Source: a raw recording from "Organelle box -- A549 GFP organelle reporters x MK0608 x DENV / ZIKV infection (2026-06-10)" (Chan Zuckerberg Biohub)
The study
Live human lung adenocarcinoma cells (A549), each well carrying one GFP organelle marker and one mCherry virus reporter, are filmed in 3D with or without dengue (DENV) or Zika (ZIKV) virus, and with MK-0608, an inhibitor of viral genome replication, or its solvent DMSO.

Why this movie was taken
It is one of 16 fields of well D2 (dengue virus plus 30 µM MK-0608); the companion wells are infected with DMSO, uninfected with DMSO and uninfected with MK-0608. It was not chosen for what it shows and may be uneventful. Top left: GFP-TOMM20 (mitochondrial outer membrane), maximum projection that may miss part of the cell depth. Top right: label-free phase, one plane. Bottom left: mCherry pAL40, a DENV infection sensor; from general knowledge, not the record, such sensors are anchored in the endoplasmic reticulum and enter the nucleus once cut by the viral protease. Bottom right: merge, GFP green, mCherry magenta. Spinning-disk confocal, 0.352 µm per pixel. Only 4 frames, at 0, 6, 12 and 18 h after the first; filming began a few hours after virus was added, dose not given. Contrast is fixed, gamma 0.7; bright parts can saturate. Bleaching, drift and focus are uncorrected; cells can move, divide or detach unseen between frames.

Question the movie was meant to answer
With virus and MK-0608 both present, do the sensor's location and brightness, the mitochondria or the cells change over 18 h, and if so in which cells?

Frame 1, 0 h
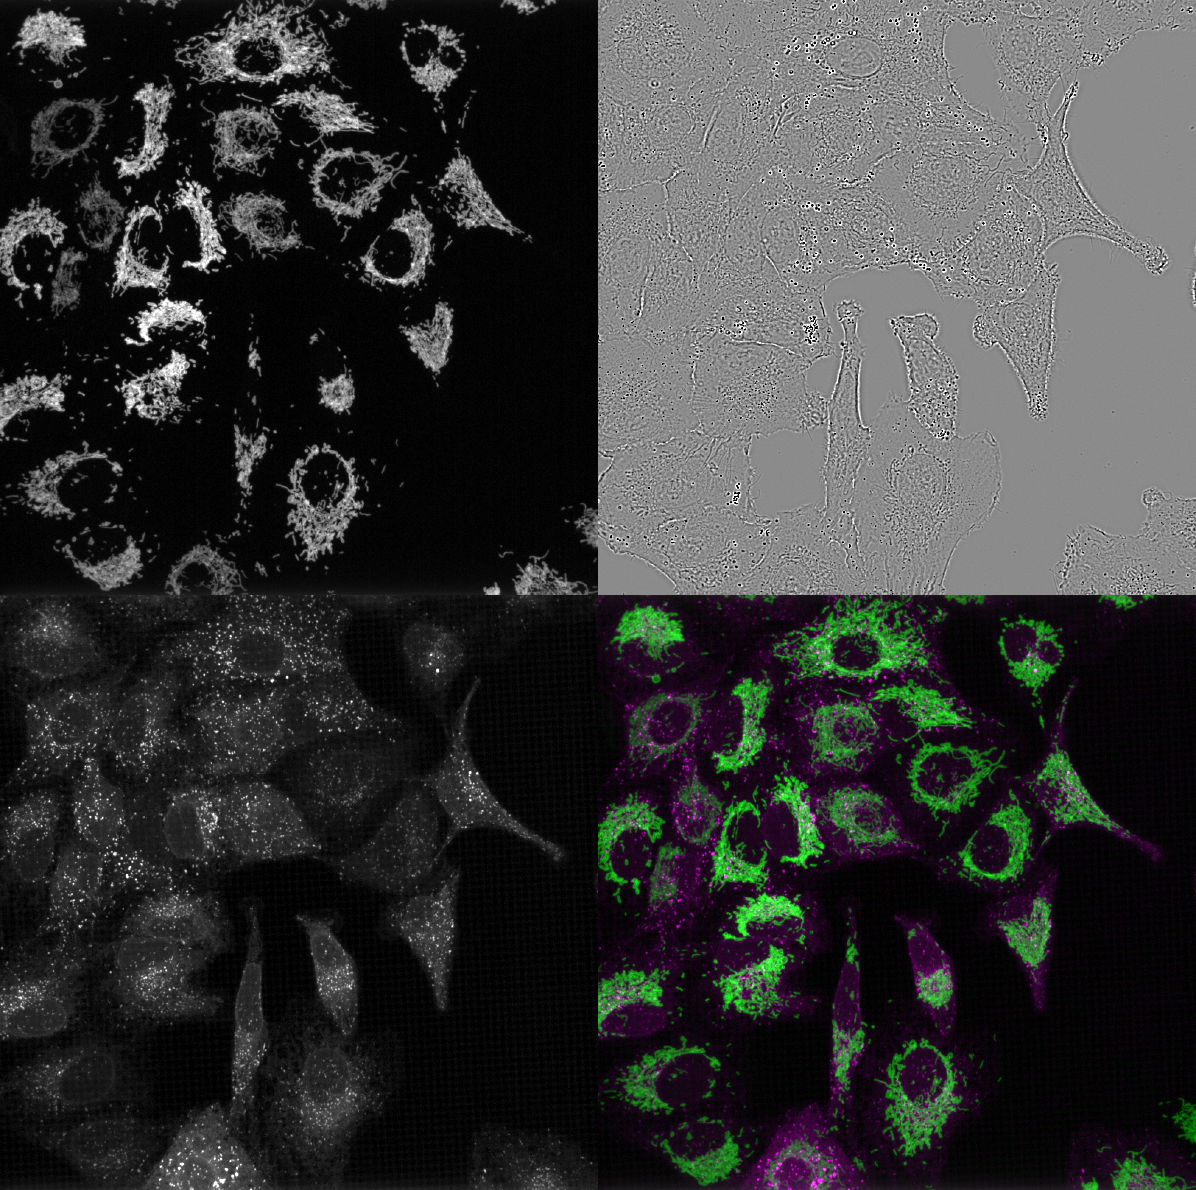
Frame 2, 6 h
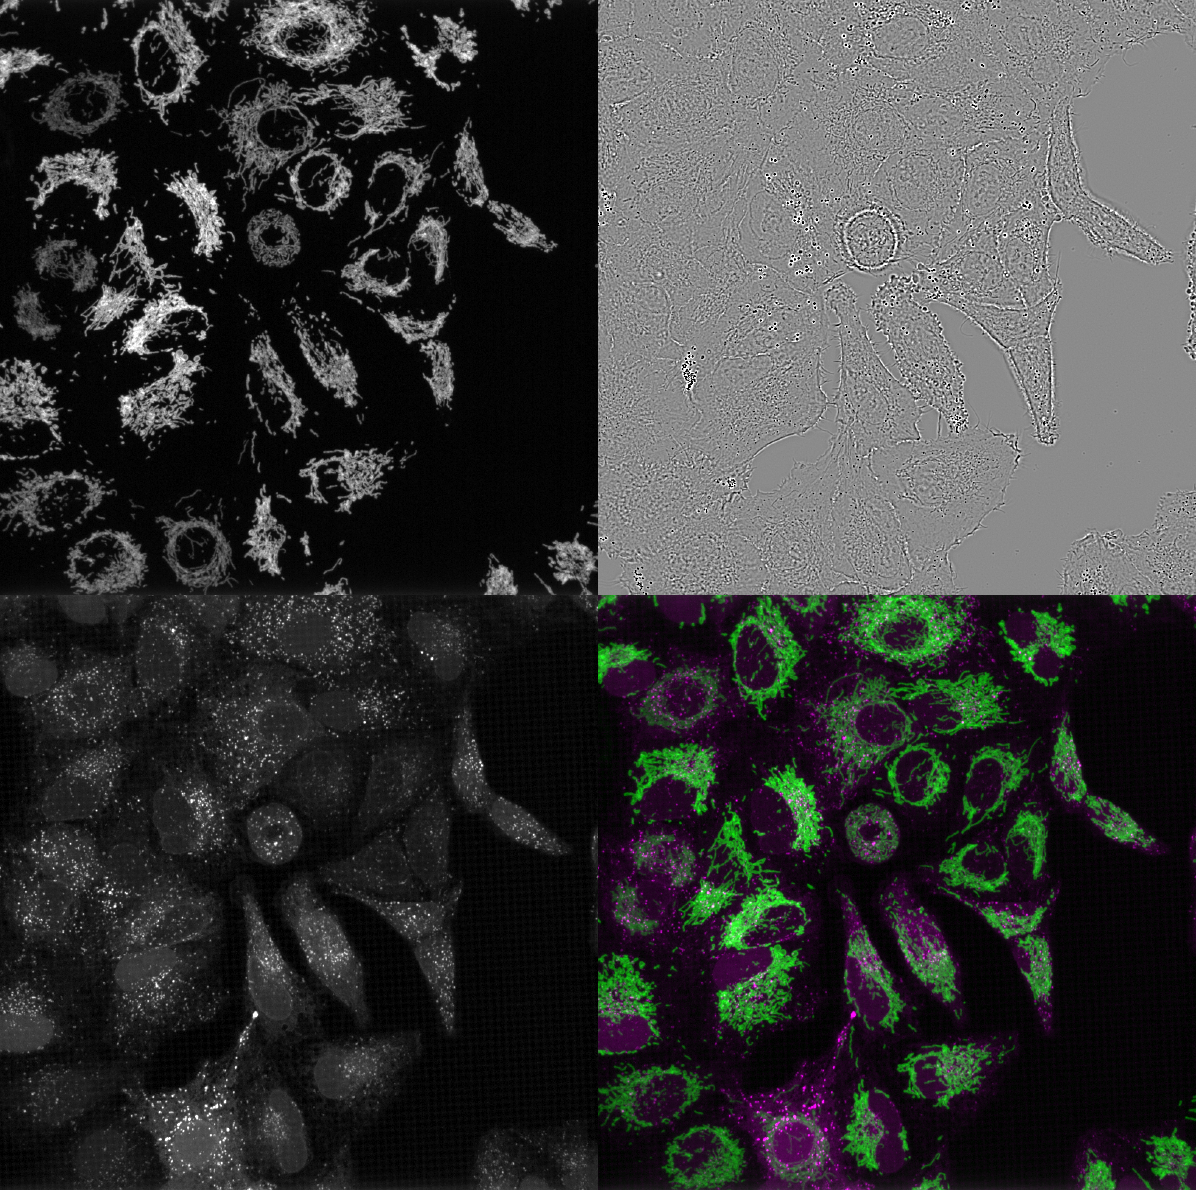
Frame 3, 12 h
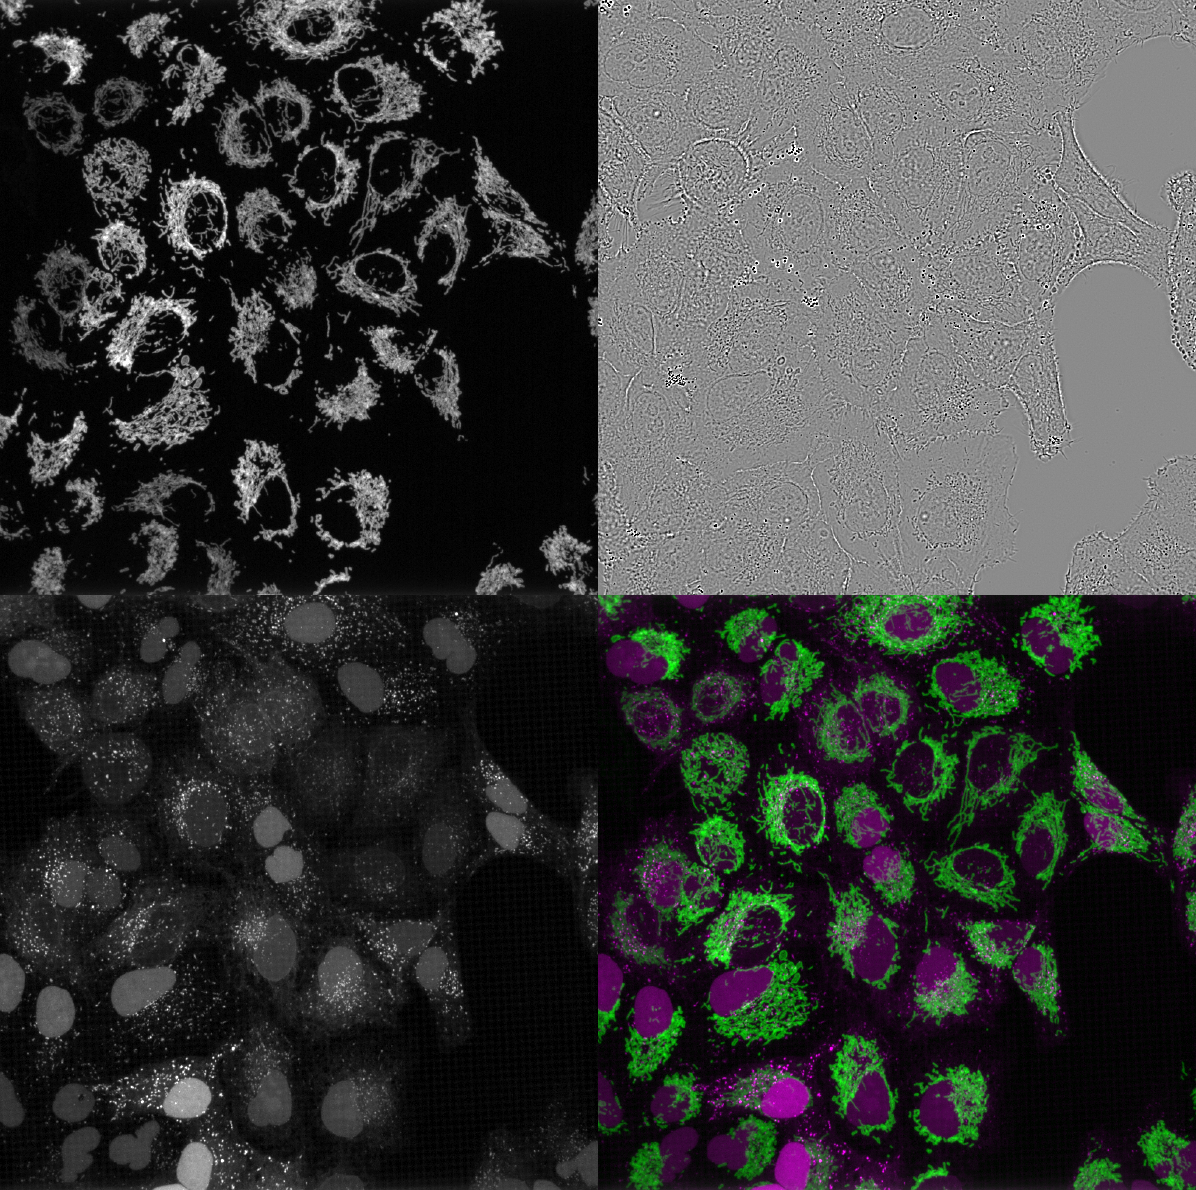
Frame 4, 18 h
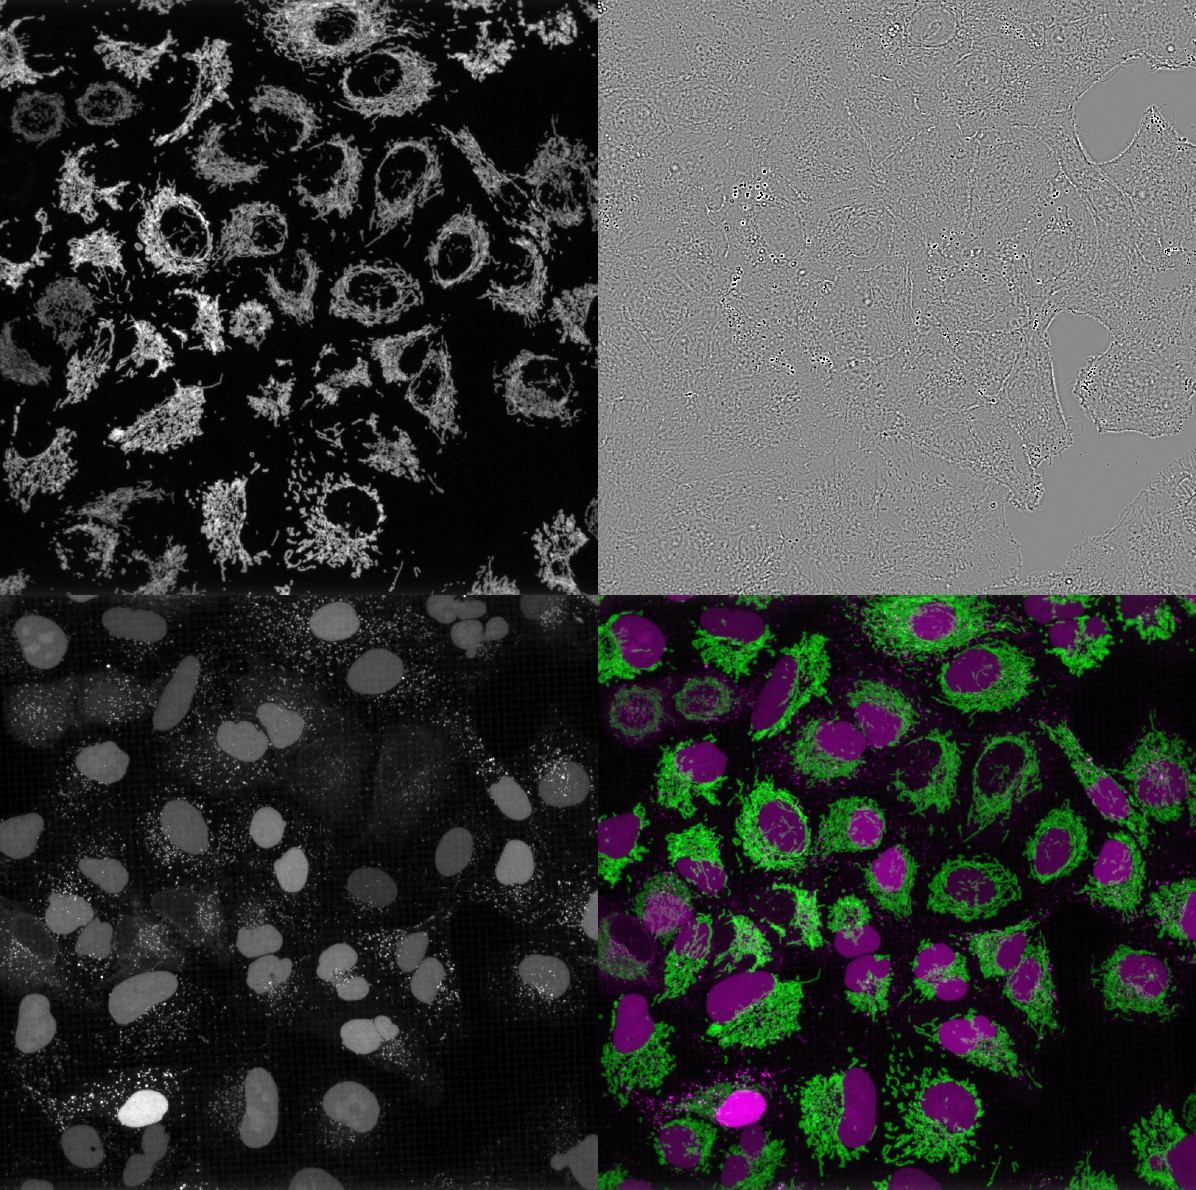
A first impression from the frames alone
MK-0608 seems to delay sensor relocation rather than reduce the final fraction of switched cells. Seen: nuclear filling rises from about a third of cells at 6 h to about 60% at 12 h and about 85% at 18 h, with darkening cytoplasm, although 30 µM replication inhibitor is present. From the earlier comparison: uninfected fields stay unfilled, and infected DMSO fields reach similar levels about 6 h sooner. Inference: the drug slows protease build-up without setting up a stable protected population. Because freed mCherry accumulates, the sensor may integrate low protease activity from incoming RNA translation or residual replication until nearly every cell is positive, so the nuclear positive fraction would be a poor late endpoint for inhibitors of genome copying.

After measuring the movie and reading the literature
Dengue sensor switches later beside an antiviral
In the one dengue-infected well given a viral-copying inhibitor, 84 of 99 measured nuclei in two fields had still filled with the infection sensor by 18 h, against 106 of 111 in the one untreated infected well, and they filled about 6 to 9 h later and less strongly; whether the drug is the cause is untested.

The test that a drug effect most needs, replicate wells at matched virus dose, cannot be run: there is one well per arm and no dose is recorded. What follows describes two fields of each infected well.

Cells in this field begin with the dengue sensor on internal membranes and in puncta. Over 18 h most move it into the nucleus while the cytoplasm darkens, although MK-0608 is present. By eye about 10 of 40 nuclei are weakly filled at 6 h, 36 of 50 at 12 h and 43 of 50 at 18 h.

Strictly detected filled nuclei at 0/6/12/18 h number 2/2/16/30 and 1/1/10/36 in the drug fields, and 0/16/30/40 and 0/13/41/37 in DMSO. Neither uninfected field exceeds one. Filling therefore follows virus exposure, and it is later in the drug well.

'Delay without a lower final fraction' goes too far. At 18 h, 84 of 99 hand-placed nuclei in drug exceed a nuclear:cytoplasmic ratio of 4, against 106 of 111 in DMSO, and median ratios are 13.2 and 10.4 against 34.4 and 24.1. The fraction gap is small, and D2_10 and C2_13 barely differ. In the one pair of fields compared at each step, the lag grows from about 6 h to 8-10 h. DMSO cells are near the ceiling by 12 h, and 18 h is not an end state.

Some measurements count against a strong reading. DMSO fields were somewhat brighter in sensor at 0 h; allowing for that, 18 h nuclear brightness is 3.6-4.5 against 4.7-5.2, and a cruder whole-field correction makes the fields overlap. A looser detection cut cannot tell D2_13 at 6 h from uninfected cells. Placement was not blinded.

The simplest explanation is that replication was only partly restrained, so protease built up more slowly while the sensor kept summing it. Cause and mechanism are both untested. Unequal infection of the wells is a serious rival. Protease from incoming genomes alone is less likely, since filling is still rising steeply and 7DMA can nearly abolish Zika antigen.

The ingredients are known. The nearest opened paper shows 7DMA suppressing Usutu virus at 24 h but not 48 h at the lower doses. Similar sensors translocate from about 8 h after dengue infection, and a sensor titration fell with a related nucleoside. I found no published time-lapse of such a sensor beside MK-0608; that is all that is new. The lesson is modest: use onset time or nuclear:cytoplasmic ratio rather than the late positive fraction.

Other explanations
1. Wells differ in virus dose, entry time, density or sensor level, not drug effect (about 27%). For: one well per arm, dose not given, fields not independent, C2_13 is denser and brighter at 0 h. Against: C2_7, close to D2_10 in cell area and starting sensor level, also fills early (16 against 2 at 6 h). Not excluded.
2. Translation of incoming genomes alone supplies the protease, copying being blocked (about 8%). For: copying inhibitors do not stop first-round translation (general knowledge). Against: N:C still rises steeply between 12 and 18 h (5.3 to 13.2); 7DMA nearly abolishes Zika antigen (other virus and cells). Not excluded.
3. Drug slows sensor synthesis or nuclear import (about 4%). The uninfected drug field keeps its sensor and gains cells, but import was not tested.
4. Imaging artefact, mitosis or nuclear rupture (<1%). Uninfected fields processed the same way do not fill.

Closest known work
NEAREST: PMC12737359 (passages read): 7DMA against Usutu virus; about 10-fold lower yield at 24 h, no effect at 48 h at the same lower doses (Vero), and efficacy lost if added late. Same drug by general knowledge and same 'slows rather than stops' pattern; different virus, cells and readout.
PMC9640912 (passages read): ER-anchored NLS reporter cut by DENV protease; live U2OS cells translocate from about 8 h, half-maximum about 14 h, none in mock. Same sensor logic; no antiviral in the passages read.
PMC5697845 (passages read): DENV protease-sensor cells with the related 2'-C-methyladenosine; at 24 h the sensor titre fell dose-dependently and agreed with virus yield. Same nucleoside class; it titrated released virus, with no time-lapse of treated cells.
PMC4862633 (passages read): 7DMA nearly abolishes Zika antigen at 11 uM. No sensor kinetics.
PMC9382109 (passages read): HCV inhibitors weaken when added to an ongoing infection.
PMC10699615 (passages read): JNJ-1802 and DENV RNA kinetics; other drug.
PMC11271582 (searched within): no sensor kinetics in the passages returned.
LEFT AS NEW: only the per-cell time course of a DENV cleavage sensor beside MK-0608, in four fields of two wells.

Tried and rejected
Adaptive threshold with watershed outlined unfilled cytoplasm (29-45 objects in uninfected fields); replaced by strict edge-contrast detection and hand-placed nuclei. Rejected: 'a third filled at 6 h' as firm (strict count 2); 'pure delay' (lag grows in the one pair compared); 'same final fraction' (84/99 against 106/111). Weakened: lower absolute brightness at 18 h, part of which is starting sensor level. Not done: hand-placed nuclei at 6 and 12 h in D2_13 and C2_13; blinding; single-cell tracking (6 h steps are too coarse); remaining drug and uninfected fields (limit of five movies).
PROCESSING: the record calls GFP a maximum projection and does not say how mCherry was projected. Projection could overlay puncta on nuclei but would not give uniform, sharp-edged nuclei only in infected fields; uninfected fields went through the same processing. Contrast is fixed, gamma was undone before measuring, and saturated pixels are <=0.12%. Excerpting could matter: four frames cannot time onset, and I measured 2 of 16 fields per infected well, chosen from those offered.

